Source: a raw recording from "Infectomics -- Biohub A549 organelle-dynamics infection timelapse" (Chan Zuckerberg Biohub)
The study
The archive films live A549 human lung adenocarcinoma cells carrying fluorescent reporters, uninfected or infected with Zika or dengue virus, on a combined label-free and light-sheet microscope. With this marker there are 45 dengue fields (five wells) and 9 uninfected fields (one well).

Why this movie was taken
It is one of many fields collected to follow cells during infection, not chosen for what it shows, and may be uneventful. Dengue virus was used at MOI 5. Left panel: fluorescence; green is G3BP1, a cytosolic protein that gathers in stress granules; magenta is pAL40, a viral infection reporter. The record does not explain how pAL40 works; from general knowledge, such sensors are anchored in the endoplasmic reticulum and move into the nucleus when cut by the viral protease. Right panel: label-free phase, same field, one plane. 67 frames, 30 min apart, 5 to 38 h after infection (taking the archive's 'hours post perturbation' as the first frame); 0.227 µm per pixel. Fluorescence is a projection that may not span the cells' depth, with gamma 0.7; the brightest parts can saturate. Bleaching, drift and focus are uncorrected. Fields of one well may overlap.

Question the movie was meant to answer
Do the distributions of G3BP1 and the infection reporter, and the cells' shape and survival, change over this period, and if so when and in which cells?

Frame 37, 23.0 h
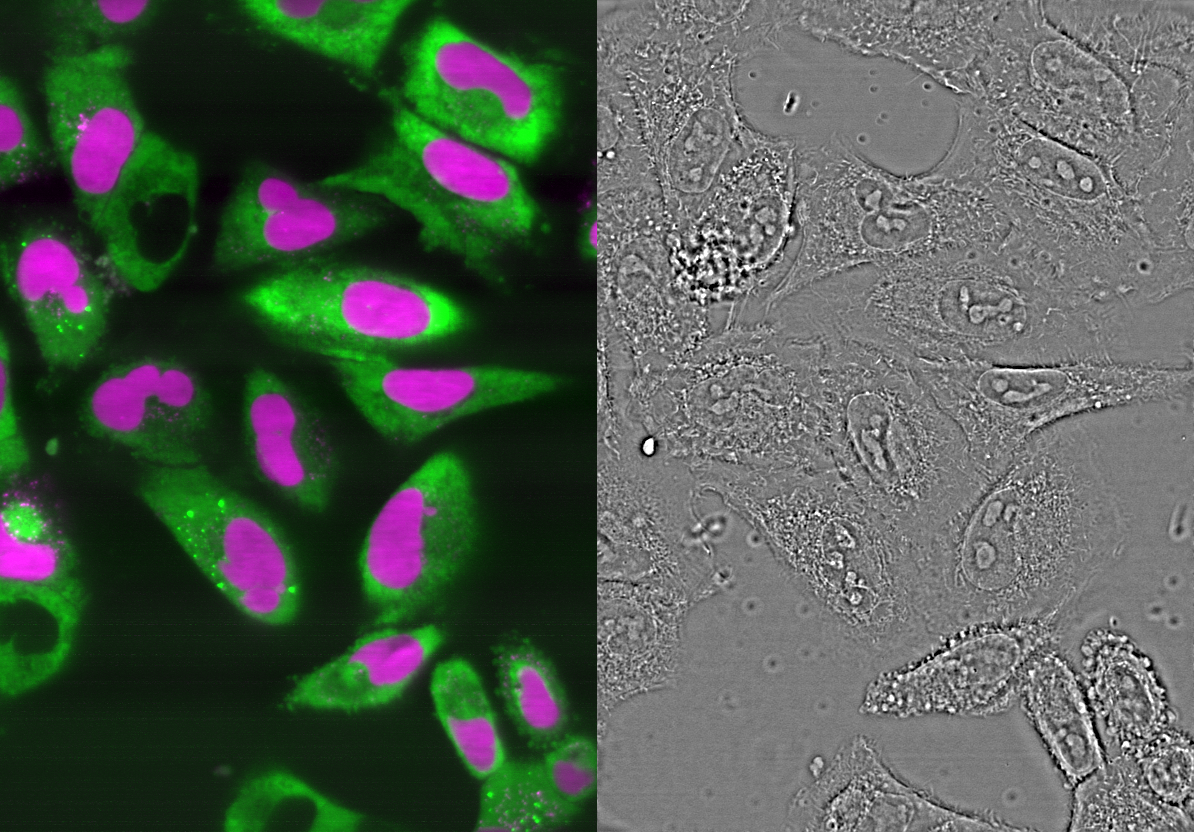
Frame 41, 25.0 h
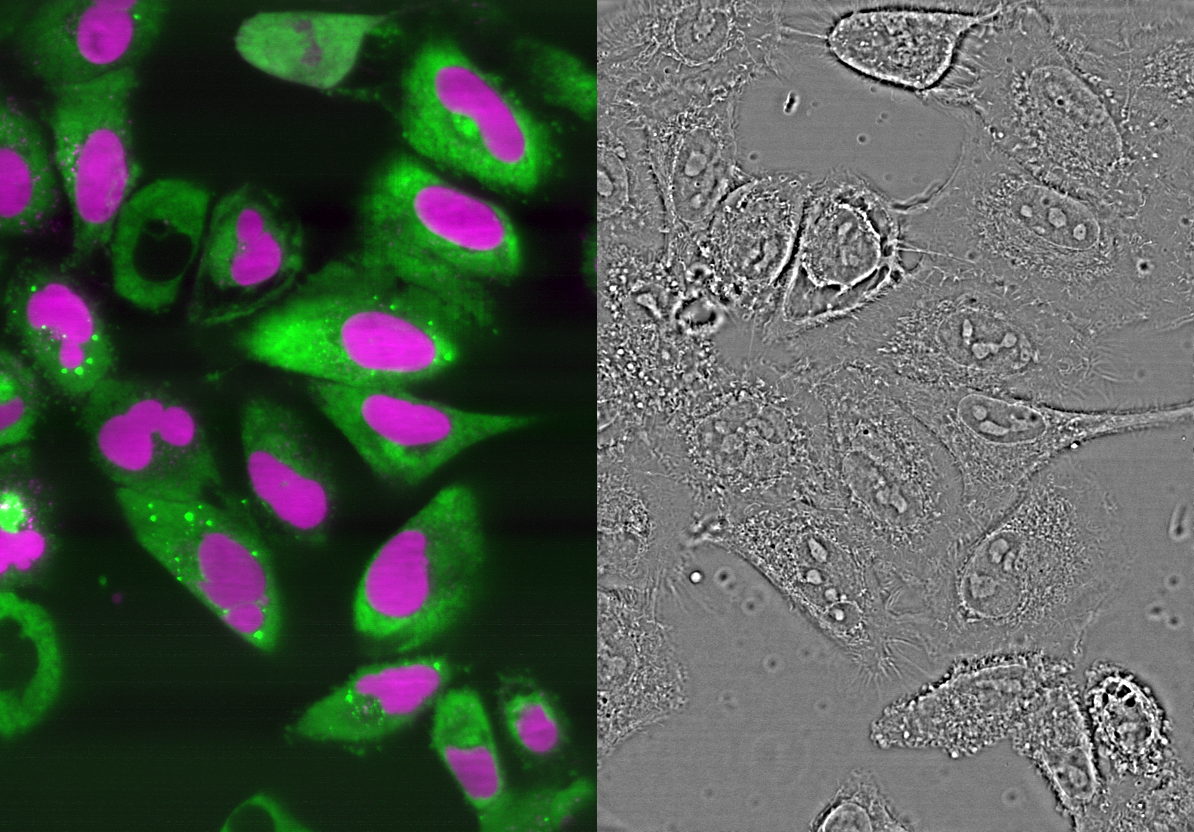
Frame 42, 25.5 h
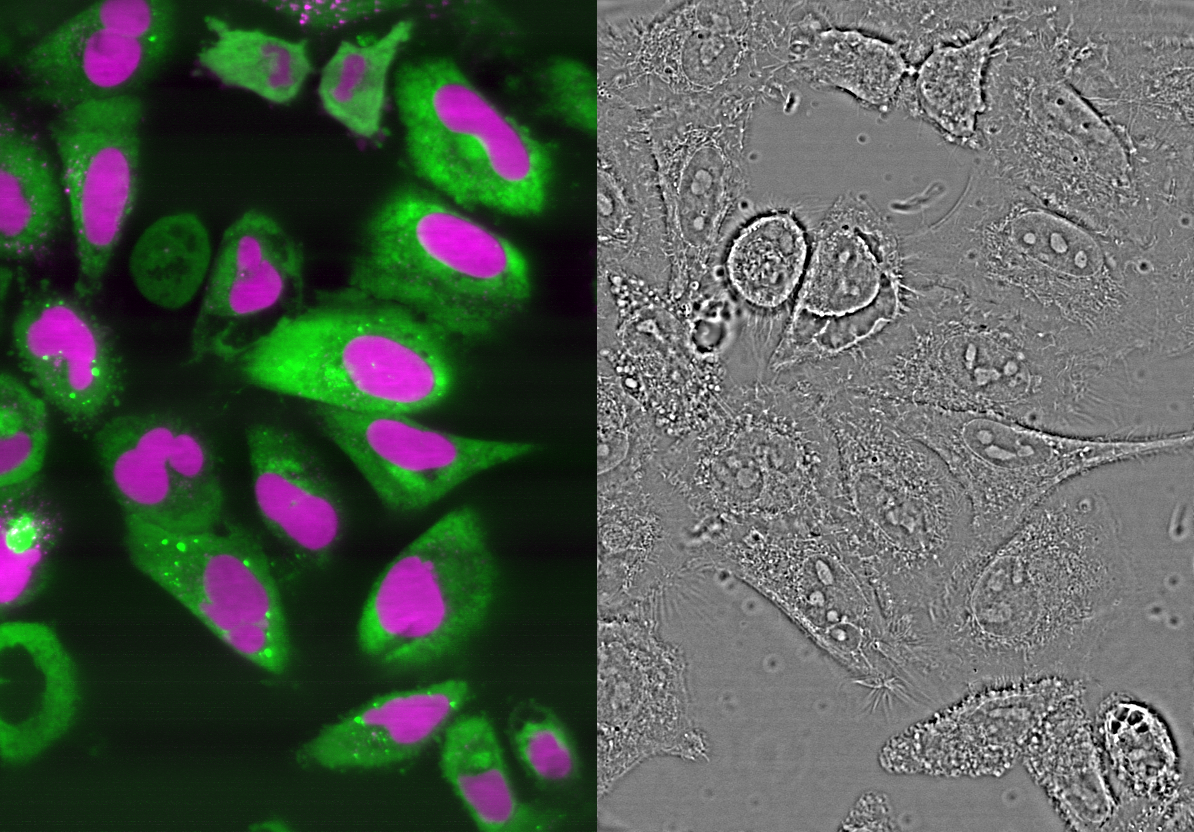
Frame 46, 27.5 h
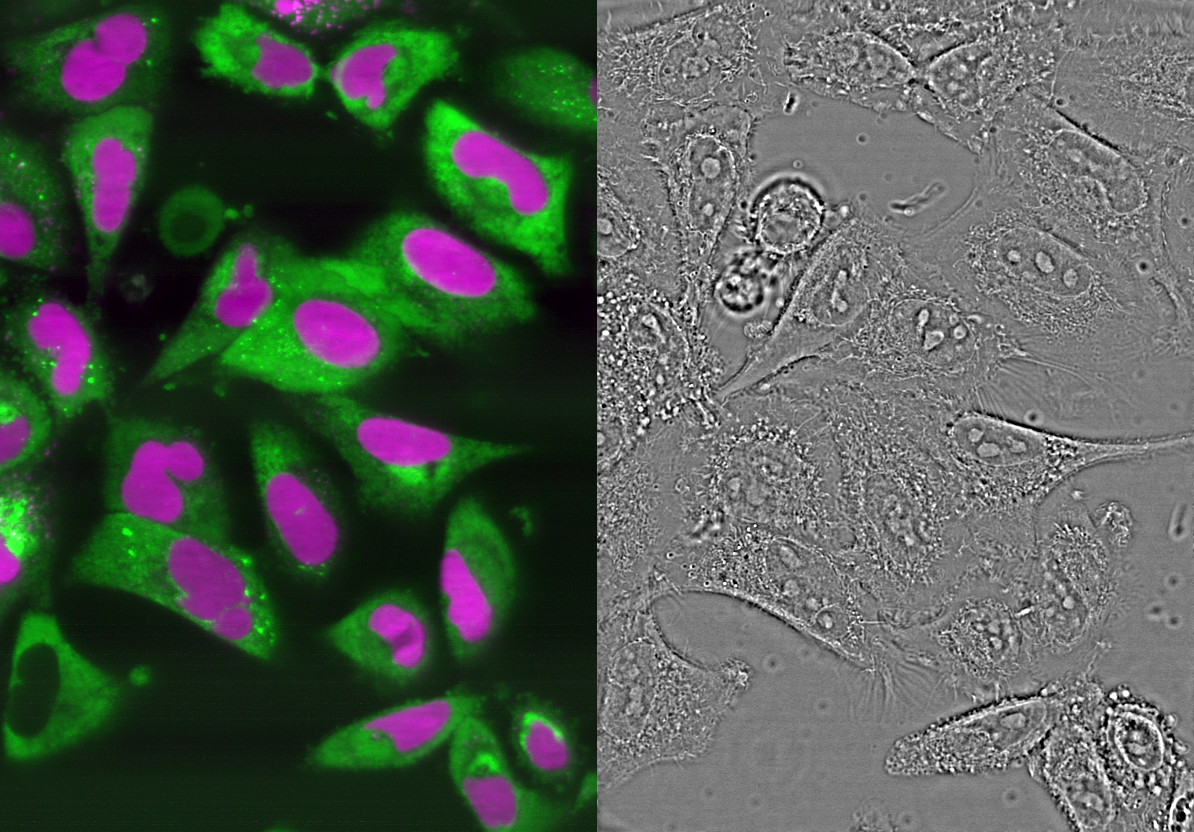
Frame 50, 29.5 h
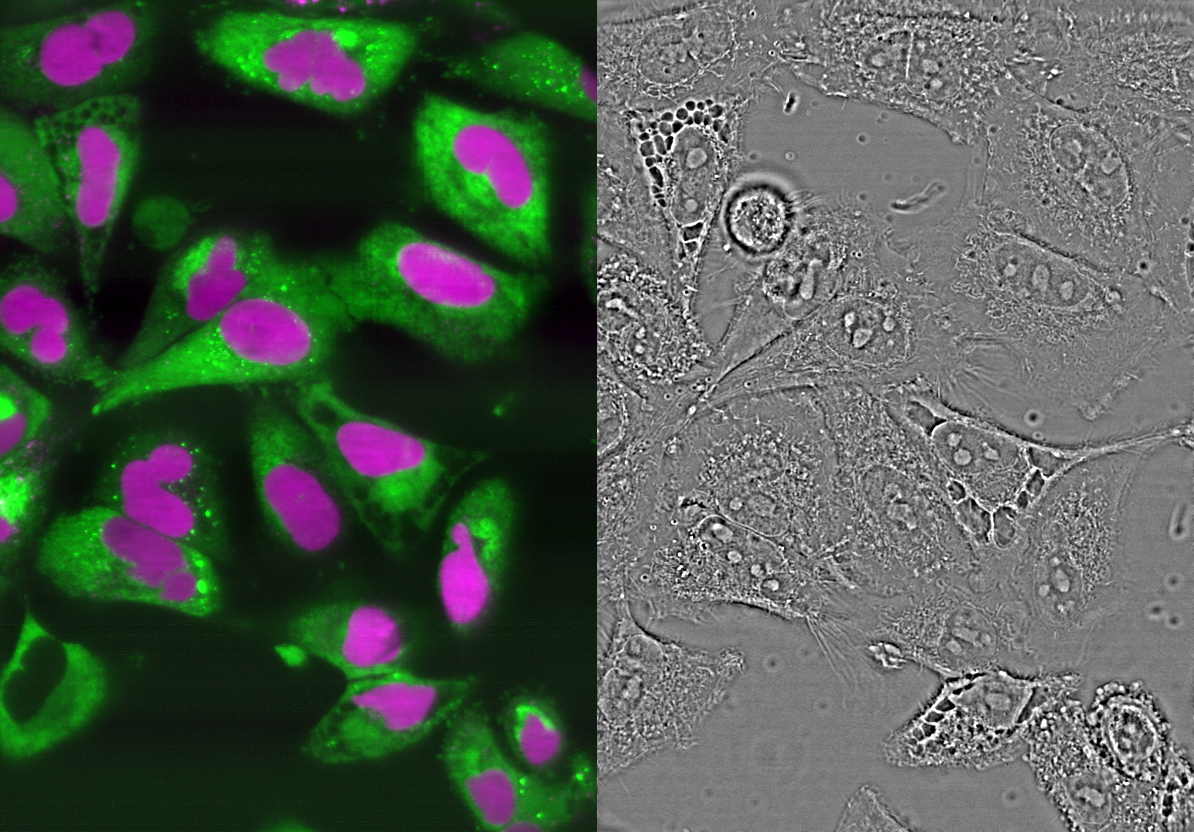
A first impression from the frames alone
G3BP1 packs into one dense, long-lived body against the nucleus, unlike ordinary stress granules. Seen: G3BP1 in the left-edge cell gathers into one large body in the nuclear concavity, ringed by pAL40 puncta. In the central cell a compact body stays pressed against one side of the nucleus for about 10 h, brightening relative to its cytoplasm up to the last frame, while granules in other cells come and go. Known: stress granules are usually multiple, scattered and reversible, and flaviviruses replicate on remodelled perinuclear ER. Inferred: G3BP1 may be held at a replication site, an aggresome-like centrosomal deposit or an aged, hardened condensate. The background explains none of these. Earlier notes found the pattern in other dengue wells and not in the uninfected fields checked.

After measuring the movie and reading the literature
Stress-granule protein gathers beside the nucleus in dengue
In at most 12 cells counted across four dengue-infected fields, a protein normally spread through the cell fluid collected into one large mass beside the nucleus; none was accepted in the two uninfected fields examined, and what the mass is remains untested.

What cannot be tested comes first: these movies hold no viral RNA, viral protein, ER, centrosome or inert cytosolic marker. They show where G3BP1 gathers, not why.

G3BP1 is normally spread through the cytosol and gathers into small stress granules. In some dengue-infected cells it also gathers into one large mass beside the nucleus. Sorting equal numbers of candidates gave 15 of 40 in dengue, at most 12 cells, and 1 of 20 in controls. The control case was a retracting cell tip, though it was reviewed after unblinding. B2 gave one, no more than a control; controls come from one well; blinding was imperfect. Automatic scoring separated the groups only weakly (54 of 170 against 9 of 62), and a first detector not at all. The link with infection is therefore an association in the movies opened.

In the central cell a bright zone lasts from 25.5 to 38 h, but a compact reticulate body only from 31.5 h. Before that, vacuoles press the cytoplasm against the nucleus, and one track already gives a 5-fold ratio in this smooth state, falling to 2.6 before rising to 5.5. From 32 to 37 h the body itself brightens 1.8-fold, with saturation making this a lower bound. The left-edge mass condenses, loosens and partly regathers. 'Long-lived' holds; 'one dense body' holds only for parts of the record, and a hardened condensate fits poorly.

Could the display have made it? The projection can turn a thick heap of cytoplasm into an apparent body, and magenta is also 1.2-1.8-fold higher there. For the late body, 5.5-fold green against 1.2-fold magenta, with internal structure, makes thickness alone unlikely but not excluded. Size reduction softens edges; gamma was undone; averaging is not involved.

The best explanation is infection-linked gathering at the perinuclear ER/replication zone (about 45%). Against it, many reporter-positive cells lack a body, and some B1 cells with dark nuclei have one. A centrosomal aggresome-like deposit is the main structural rival.

The record has no paper. The nearest paper opened shows G3BP puncta on dsRNA beside convoluted membranes in fixed flavivirus-infected cells; others place G3BP1 with Zika replication complexes and dengue RNA. What remains new is the live record of one large, changing G3BP1 mass in dengue. Staining for dsRNA, NS3, vimentin and gamma-tubulin beside an inert cytosolic dye would decide.

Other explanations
1. Aggresome-like or vimentin-caged centrosomal deposit (about 20%). FOR: single, often in the nuclear concavity, late. AGAINST: masses loosen and regather. REFUTE: no vimentin or gamma-tubulin there.
2. Cytoplasmic thickness, projected (about 20%; likely contributes at f42-53). FOR: no inert reference; magenta in the body also exceeds the surrounding ring in all 7 frames measured (1.2-1.8-fold, highest at f50), although nuclear glare could cause this; ratio already high in the squeezed smooth state. AGAINST: at f62 green is 5.5-fold but magenta 1.2-fold; vacuoles have receded and the body is reticulate; no such compact body accepted in mock. REFUTE: an inert fluorophore does not show it.
3. Large or aged stress granule (about 10%). FOR: G3BP1-rich, and granules occur in the same cell. AGAINST: no fusion of granules into it seen at 30 min intervals; the left-edge mass opens. REFUTE: no TIA-1/eIF3B/poly(A).
4. Crosstalk, saturation, focus or a generic dying-cell change (about 5%). AGAINST: body present before saturation, green 0.4-0.8 against magenta 0.02-0.03; the central cell stays spread to 38 h.

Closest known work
NEAREST: PMC8857493 (opened): in JEV infection G3BP puncta overlap dsRNA and lie beside NS3-marked convoluted membranes; JEV and dengue promote stress granules only when VCP is inhibited. Same: flavivirus, G3BP1 at the replication zone. Differs: puncta, fixed cells, VCP inhibition.
PMC6613768 (opened): G3BP1 with Zika replication complexes (dsRNA/NS5, fractionation). Differs: Zika, fixed Huh7.
PMC4081823 (opened): dengue-2 RNA binds and colocalises with G3BP1, fixed HuH-7; no large body in the passages read.
PMC9640912 (opened): live dengue, protease reporter, perinuclear ER increase; no G3BP1.
PMC10830107 (opened): A549; G3BP1 condenses Zika/West Nile RNA; G3BP1 excluded from the SARS-CoV-2 replication organelle (counts against a general rule).
Search abstracts only: PMC12282152 (SHFV recruits G3BP1 to replication sites), PMC13387004 (G3BP1 on lipid droplets in hepatitis C), PMC12968617 (vimentin cage in dengue/Zika).
LEFT AS NEW: a live record in dengue of one large juxtanuclear G3BP1 mass that changes form over hours. Not found in these searches, which cover only openly licensed papers.

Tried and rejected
First automatic detector rejected: 74-174 hits per period in every movie, controls included, 28-112 after the in-cell filter, with no dengue-specific late rise. Stricter detector: ratio >=2.2 in 54 of 170 dengue and 9 of 62 mock detections; >=2.8 in 20 of 170 and 4 of 62, so automatic scoring alone separates the groups weakly and the contrast rests on sorting by eye. That blinding was imperfect, as full fields had been viewed first. Five further candidates were called uncertain: 3 dengue, 2 mock. Puncta shell as a general feature and phase roughness as a marker: not supported. Not done: per-cell prevalence, body onset before f30, field B3, two control fields.

